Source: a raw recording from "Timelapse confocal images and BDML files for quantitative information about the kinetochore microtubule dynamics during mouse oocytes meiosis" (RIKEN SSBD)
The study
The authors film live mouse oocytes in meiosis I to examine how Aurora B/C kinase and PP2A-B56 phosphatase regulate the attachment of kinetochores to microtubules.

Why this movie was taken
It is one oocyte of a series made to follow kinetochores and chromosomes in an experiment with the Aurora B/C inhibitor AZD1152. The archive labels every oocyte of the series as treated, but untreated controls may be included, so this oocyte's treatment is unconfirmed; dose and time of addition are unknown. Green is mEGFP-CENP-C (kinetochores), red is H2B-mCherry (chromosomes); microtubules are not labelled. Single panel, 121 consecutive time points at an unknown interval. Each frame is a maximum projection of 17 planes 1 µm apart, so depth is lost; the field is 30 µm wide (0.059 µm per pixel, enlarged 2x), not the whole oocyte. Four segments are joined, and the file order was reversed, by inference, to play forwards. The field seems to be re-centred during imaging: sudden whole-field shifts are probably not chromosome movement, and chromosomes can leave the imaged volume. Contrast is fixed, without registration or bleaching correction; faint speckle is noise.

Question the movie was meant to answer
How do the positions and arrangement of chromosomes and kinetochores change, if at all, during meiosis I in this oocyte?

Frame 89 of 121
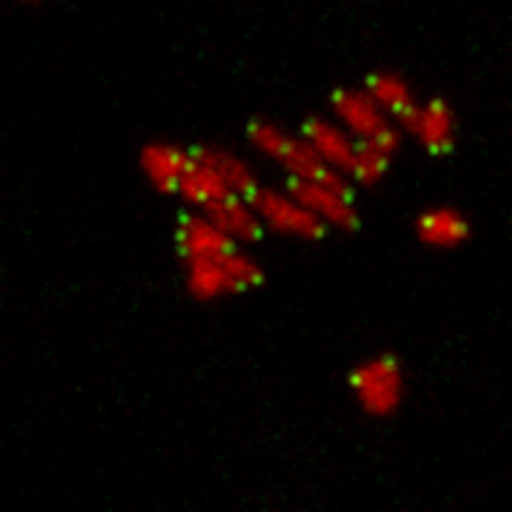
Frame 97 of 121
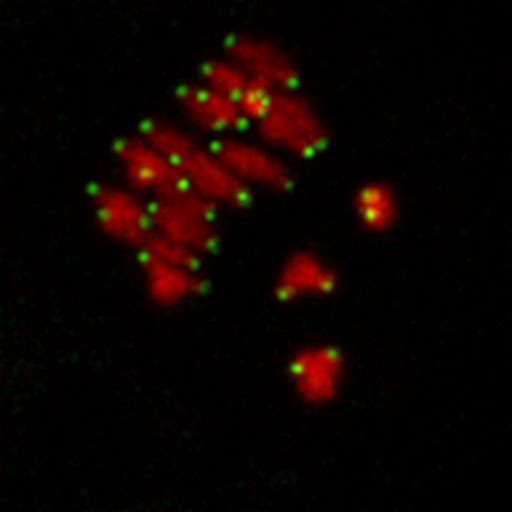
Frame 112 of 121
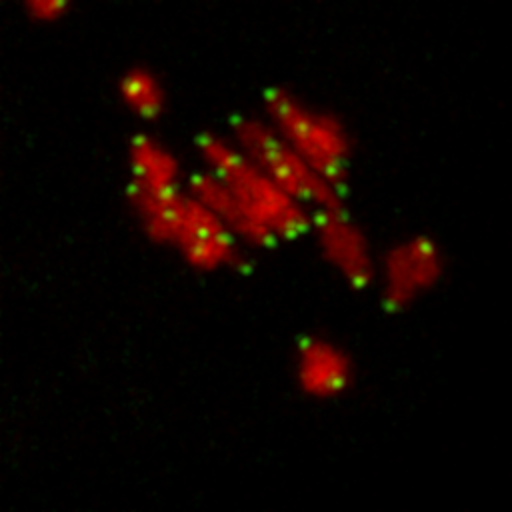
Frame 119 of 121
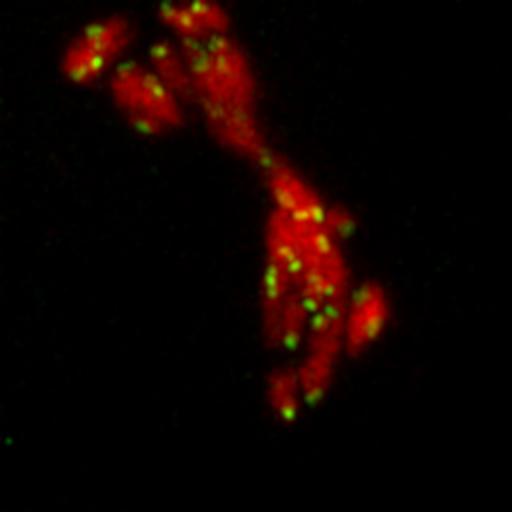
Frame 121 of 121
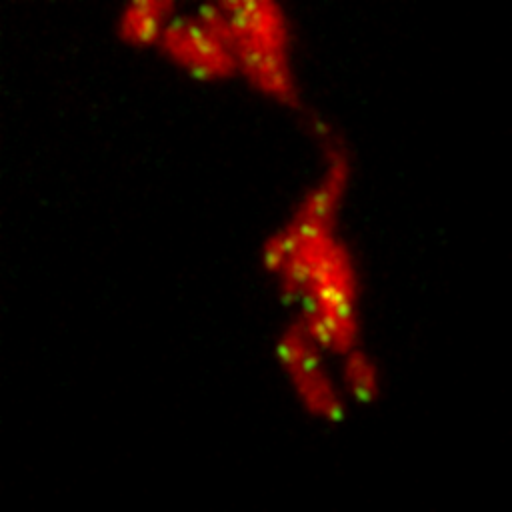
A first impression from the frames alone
The plate loses order shortly before anaphase instead of tightening. Seen: the row is compact at frames 97-103. By frame 107 it is bent and gapped, a rounded bivalent then lies off the opposite face, and at frames 112-114 bivalents are staggered along the axis with about five outside the row. Known: bivalents normally tighten into metaphase I before arm cohesin is cut. Inference: attachments may be lost or changed late, cohesion may weaken, or the spindle may be elongating. This differs from simple failure to congress, because some bivalents appear to leave after joining. Rotation toward a different view could exaggerate the loss.

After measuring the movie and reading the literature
One egg's chromosome row never finished lining up
In this one mouse egg cell, flat images suggest that the chromosome row did not fall apart from a finished state: one to four chromosome pairs lay outside it in every measured frame before the last few, at least one left and came back, and four or five lay outside just before division, one of them re-entering the view.

What cannot be tested comes first: the decisive measurement is plate thickness and joining in 3D, and the depth planes are lost. Everything below is position in a projection, in one oocyte of unconfirmed treatment.

In meiosis I, mouse bivalents normally gather at the equator and tighten before homologues separate (established knowledge). The first reader saw a compact row at frames 97-103 that was bent by 107 and staggered, with about five bivalents outside, at 112-114. Those sightings are right. The story of a finished plate losing order is not: three bivalents already lie outside the row in all eight frames at 97-104, and at least one body lies more than 5 µm off in 31 of 31 frames from 84 to 114.

The bent shape at 107 is not a net loss. One rounded bivalent appears on one face while two outliers on the other merge with the row; the off-row fraction is 0.20 at 97-104 and 0.19 at 105-110, though row thickness rises modestly. The change is a step at 111-114, to 0.29 and four or five bodies. The fraction was 0.31 at 80-88, but five bodies is the highest count from 84 onward, which speaks for some genuine late displacement. One of the five enters at the field edge.

Two bivalents move outward late: one from 4.4 to 12.7 µm, and a rod from 5.7 to 9.3 µm as its kinetochores separate from 4.3 to 6.8 µm. They do so at every axis angle within ±15°, while an older outlier stays at 10-12 µm. Anaphase is obvious at 115, so this may be its beginning (inference).

Leaving and returning happened earlier too. One bivalent left at 92-93 and merged again at 107 on a near-continuous track; a second left at 88-89 in one step and merged at 106-107. Whether the second had joined before is judged by eye. Marked outliers keep paired kinetochores, giving no sign of early cohesion loss.

None of three other oocytes shows clear loss of a compact row. L6 has no body off the row in its last 26 frames and divides cleanly. In 120716_L12 the count rises to six with a more face-on view, showing that projection can produce apparent loosening.

Incomplete alignment with some reversible exchange is the best reading, about 65%. The nearest paper opened, PMC3937256, reports such oscillation with mutant Aurora C. The probable source paper could not be read. The cause is untested.

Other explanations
(a) A distinct late destabilisation on top of earlier exchange: about 0.20. For: 2-3 bodies off at 109-110 becomes 4-5 at 111-114; off-row fraction 0.20 to 0.29; R and the rod move outward by about 8 and 4 µm. Against: one body enters at the edge; the fraction was 0.31 at 80-88; the row was never complete. Loss from a finished plate, as first written, is contradicted by the three outliers already present at 97-104.
(b) Frames 112-114 are already early anaphase: likely contributor, about 0.5, not exclusive. For: rod kinetochore separation 4.3 to 6.8 µm; overt anaphase at 115. Against: R moves from 110-111; R, B and L separations stay at 3.7-4.5, 2.9-3.6 and 1.2-2.1 µm.
(c) Weak arm cohesion before anaphase: about 0.05. Marked outliers keep two kinetochores on one body to 114.
(d) Projection, tilt, rotation or field entry alone: about 0.15. For: other2 shows a rise to 6 with viewing angle; one body enters at the edge; depth overlap could hide outliers. Against: R and the rod move outward at every axis angle within ±15° (at least 5.2 and 2.4 µm), and B stays within 10.0-12.4 µm in the same frames. Out-of-plane tilt is not excluded.

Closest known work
Nearest opened: PMC3937256 (passages). Live mouse oocytes with mutant AURKC: chromosomes 'oscillated between nearly aligned and misaligned for the duration of the imaging', unlike controls. Same: reversible misalignment in meiosis I. Differs: genetic perturbation; no per-bivalent tracks to anaphase in the passages read. Left as new: only these tracks in one oocyte up to anaphase.
PMC11442388 (opened, passages): AZD1152 in metaphase II with CENP-C/H2B tracking; Aurora B/C maintains alignment. Differs: meiosis II, acute addition.
PMC12214816 (opened, passages): uses >5 µm from the equator as misalignment; checkpoint less stringent in oocytes. Differs: MPS1 inhibition.
PMC7363986 (opened): second-hand on attachment instability.
PMC3220673 (opened): a single bivalent keeps the checkpoint active.
PMC3898714 (abstract only): says the first meiotic division is unaffected by rare misaligned bivalents.

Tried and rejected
Automatic kinetochore pairing mispaired crowded regions and has a distance prior near 2.8 µm, so only hand-marked separations are quoted. Largest-component SD jumps as bodies merge. Minimum-SD axis disagreed with stripes when the row bent. The off-row fraction reproduces the visible tightening in L6; the body count agrees. The count fails when bodies touch (101), when the row fragments (90, 108) or when bivalents are out of field. My first wording that bivalents 'join and leave repeatedly' was narrowed: more than one round applies to one bivalent at most, matched by eye. No track connects L or the top-left body reliably to earlier ones, and R may or may not be E.

